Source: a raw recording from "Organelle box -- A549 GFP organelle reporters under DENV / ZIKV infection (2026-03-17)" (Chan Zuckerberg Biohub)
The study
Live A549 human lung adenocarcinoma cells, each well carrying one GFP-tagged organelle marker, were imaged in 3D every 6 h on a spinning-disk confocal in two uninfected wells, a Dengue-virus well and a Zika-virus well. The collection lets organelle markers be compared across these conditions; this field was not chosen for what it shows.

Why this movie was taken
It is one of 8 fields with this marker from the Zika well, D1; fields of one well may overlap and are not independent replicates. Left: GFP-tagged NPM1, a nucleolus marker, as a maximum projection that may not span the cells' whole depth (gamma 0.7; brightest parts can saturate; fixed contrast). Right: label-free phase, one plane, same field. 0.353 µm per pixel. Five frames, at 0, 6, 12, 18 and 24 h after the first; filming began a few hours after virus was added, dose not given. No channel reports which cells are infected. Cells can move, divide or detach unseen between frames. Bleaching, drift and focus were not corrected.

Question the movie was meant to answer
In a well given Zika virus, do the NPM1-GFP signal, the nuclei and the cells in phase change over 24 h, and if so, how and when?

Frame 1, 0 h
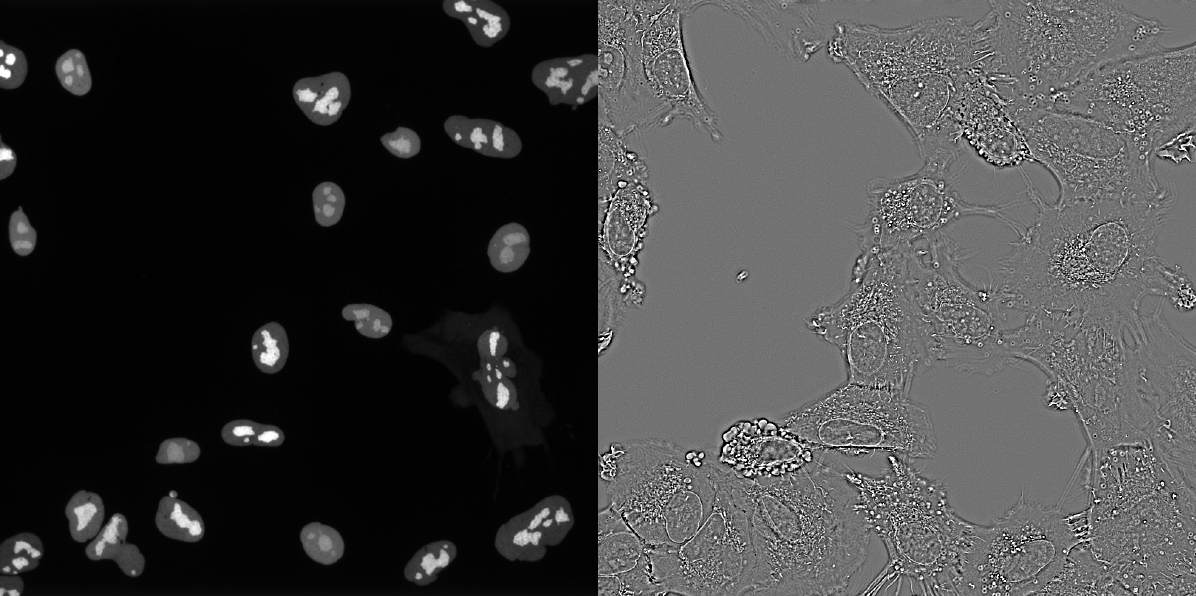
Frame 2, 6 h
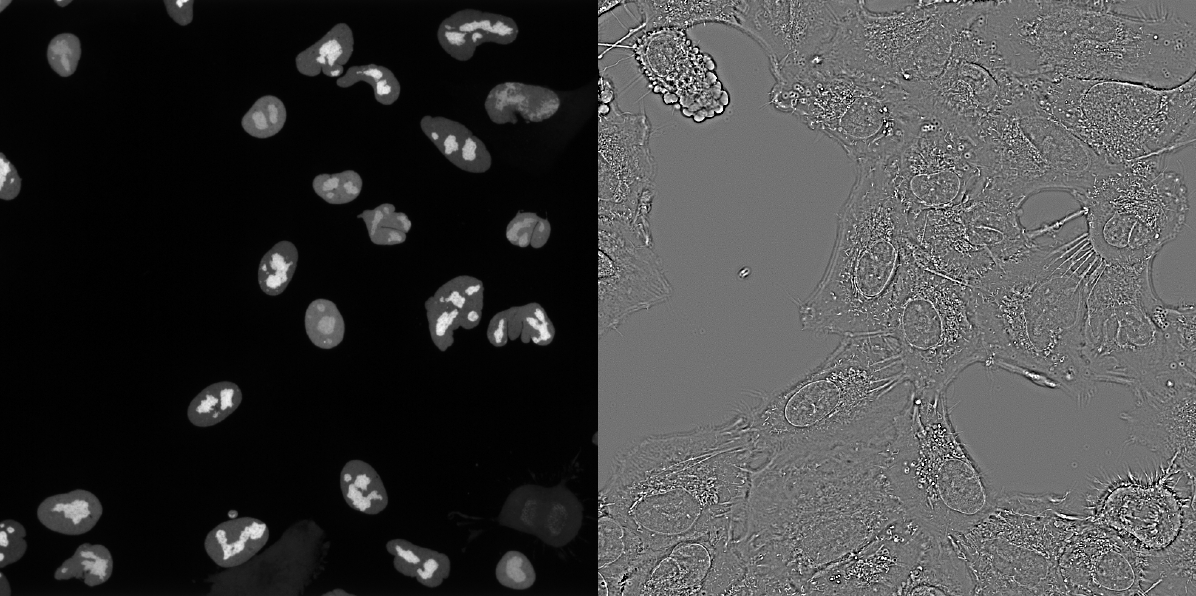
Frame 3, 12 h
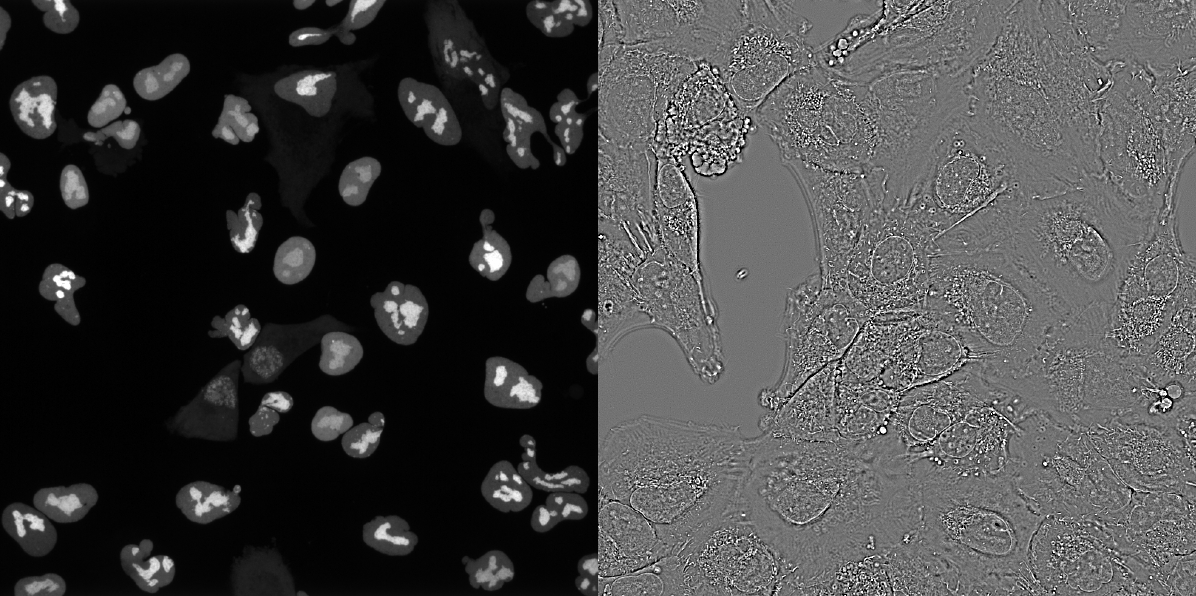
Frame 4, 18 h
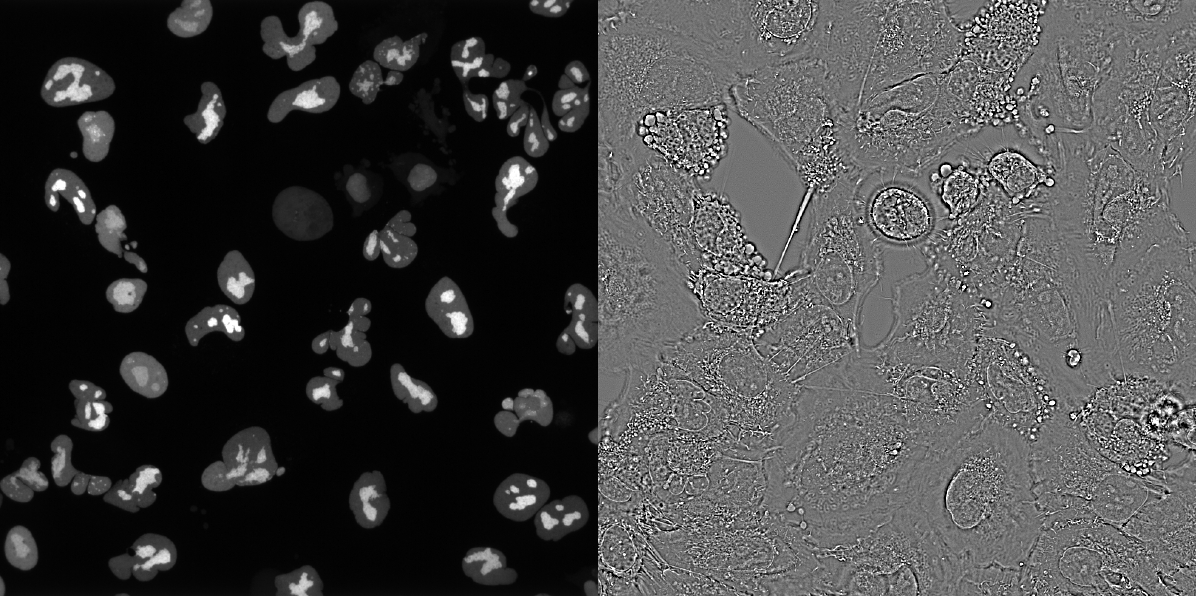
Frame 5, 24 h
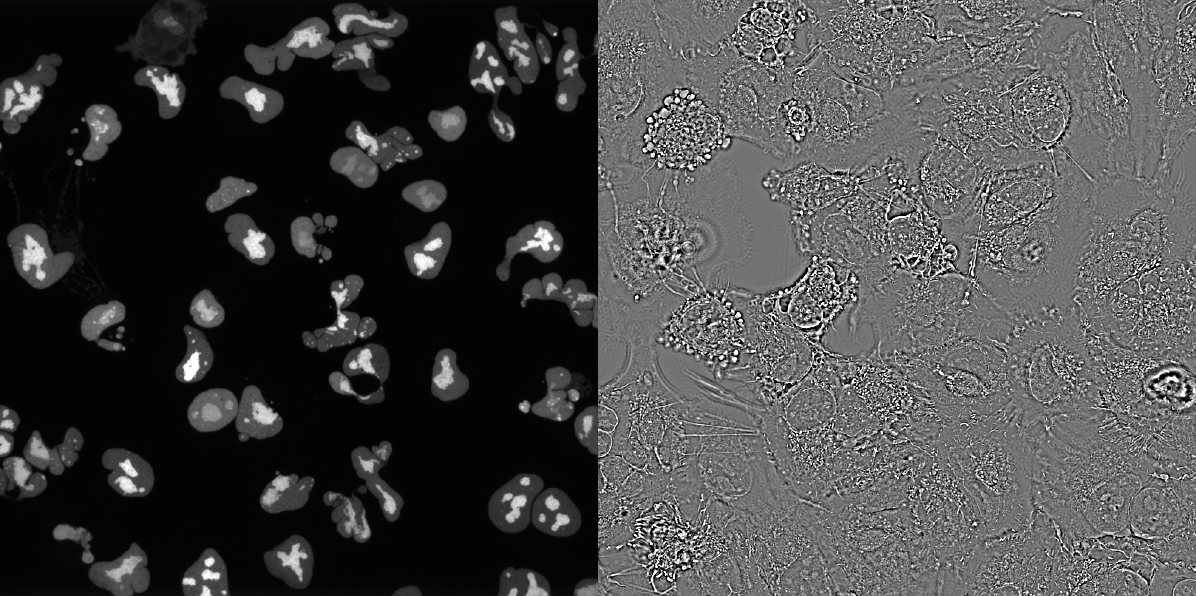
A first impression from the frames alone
Nuclei curve around a cytoplasmic centre, in one case closing to a ring. Seen: strongly indented nuclei rise from 3 of 17 (0 h) to 20 of 36 (18 h) and then hold at 18 of 35. Several are kidney-shaped with granule-rich cytoplasm in the hollow, and at 24 h one nucleus encloses a dark round space through a thin arm. Known: Zika remodels ER and cytoskeleton beside the nucleus in other cells. Inference: a perinuclear viral compartment is pushing or holding the nucleus. Cell-in-cell engulfment, a vacuole, crowding or a previous faulty division could give the same shape. Uninfected fields show it less often (12 of 66 at 24 h).

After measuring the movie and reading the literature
Nuclei become deeply dented in a Zika well
In three fields of one Zika-treated well, 38 of 86 nuclei were deeply dented at 24 h against 9 of 48 in two uninfected wells; this resembles the already published bean-shaped nuclei beside Zika virus factories, but no virus was stained here.

What cannot be decided comes first. No virus, ER, centrosome or lamin label was filmed, no infected cell is identified, and there is one Zika well. Whether a viral compartment bends these nuclei is therefore untested. The one indirect test available, granular filling of the hollow, came out non-specific: pockets were rougher in phase than the rest of the perinuclear ring in 64/87 Zika, 11/16 uninfected and 11/14 dengue cases.

What is seen is a change in nuclear shape. In this field nuclei start as smooth ovals and many become dented, C-shaped or multilobed: median solidity falls from 0.96 at 0-6 h to 0.92 at 12 h and 0.88-0.90 at 18-24 h, and concavities deeper than 3 µm rise from 2/17 to 15/33 and 13/31. Three Zika fields together give 38/86 at 24 h, against 9/48 in two uninfected wells. Solidity was alike at 0 and 6 h and lower in Zika from 12 h.

Several results limit this. At 12 h deep dents were 18/78 in Zika, 5/29 uninfected and 5/12 dengue. At 24 h dengue (7/21) is not clearly below Zika, although dengue solidity equals uninfected. Zika fields began denser. Among nuclei with at most one close neighbour the excess remains, 20/62 against 7/56 (p=0.015), but with none it is undecided, 5/21 against 1/21.

The ring is one nucleus. Its ends touch or nearly touch, and it looks closed only at low thresholds. The 56 µm2 hollow is granular and GFP-negative, which argues against a clear vacuole. ZIKV_8 shows clearer C-shapes around granules, chosen by eye.

Projection matters. A maximum projection can join nuclei at different heights, making false arms or lobes, and can hide hollows; phase is a single plane, so granules may lie at another depth. The same processing was used in all wells, so it would not by itself create the group difference, but denser Zika fields offer more overlap. Frames 6 h apart prevent following a nucleus.

The nearest paper opened, PMC8699624, reports that Zika gathers ER into a viroplasm beside the nucleus in astrocytoma cells and that the nucleus is typically distorted into a concave bean-like shape. That makes viroplasm bending the likeliest cause, about 55-60%, ahead of stress or nuclear-envelope failure, which the fragmented nuclei and blebbing cells suggest. What remains new is a count in live A549 cells and a few more extreme shapes. Staining dsRNA, calnexin, a centrosome marker and lamin in density-matched replicate wells would decide.

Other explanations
1) Stress, lamina or cytoskeletal failure, or dying cells, without a viral mass: about 20-25%. For: petal-like and fragmented nuclei and blebbing cells in Zika fields. Against: smooth C-shapes in spread cells. Needs lamin and death markers; not run.
2) Crowding or overlap, or another difference of this well: about 10%. For: Zika fields denser from the start; solidity falls with local density in Zika (rho -0.18, p=0.02). Against: with at most 1 neighbour within 100 px, 20/62 Zika and 7/56 uninfected, p=0.015; with none, 5/21 and 1/21, p=0.18, undecided.
3) Faulty earlier division: about 5%. For: small separate GFP pieces. Against: does not explain single broad hollows. Cannot be tested at 6 h spacing.
4) Engulfed cell or vacuole: under 5% overall, perhaps 15-20% for the near-ring. For: rounded, sharply bounded hollow. Against: granular texture, no separate GFP nucleus.
5) Ordinary centrosome/Golgi-side indentation: likely accounts for the uninfected baseline (9/48 at 24 h).
6) Segmentation or projection: does not account for the visible C-shapes, but touching or overlapping nuclei inflate some counts in every group.

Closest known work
PMC8699624 (opened): nearest. In Zika-infected SNB19 astrocytoma cells ER forms a toroidal viroplasm beside the nucleus (mature in 23% of infected cells at 12 h and 79% at 24 h after infection) and 'the nucleus is typically distorted into a concave bean-like shape adjacent to the viroplasm' (text citing Fig 1a-e,h, Movie S1; figure not seen). Dengue is slower, mature viroplasms at 48 h. Same: concave nuclei beside a perinuclear mass, rising within about a day. Differs: stained astrocytoma cells; here live A549, no viral label, nuclear shape counted, with near-ring and multilobed forms. Left as new: only the counts in A549 and the more extreme shapes. 
PMC10754076 (opened): ER clusters converge into 50-300 µm2 perinuclear compartments; nuclear-shape terms searched were not found. PMC13517270 (opened): NS3 alone builds a similar compartment; nuclear-shape terms not found. PMC10766649 (opened): SUN2 and cytoskeleton in flavivirus infection; nuclear-shape terms not found. PMC7381349 and PMC5915449, opened: no nuclear indentation in the passages seen. PMC9640912 and PMC9093132: abstracts only.

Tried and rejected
Granular pocket as a Zika-specific sign: rejected. Closed ring: not supported, threshold-dependent. Deep dents as a sign separating Zika from dengue: not shown. Deep-dent count separating groups by 12 h: not shown; only solidity does. GFP level driving shape: no correlation (rho 0.00). Crowding as sole cause: unlikely but not closed (no-neighbour test undecided). A first measurement of the hollow selected the whole background and failed; redone in a check. Watershed lobe splitting also cuts real C-shapes, so both counts are given.

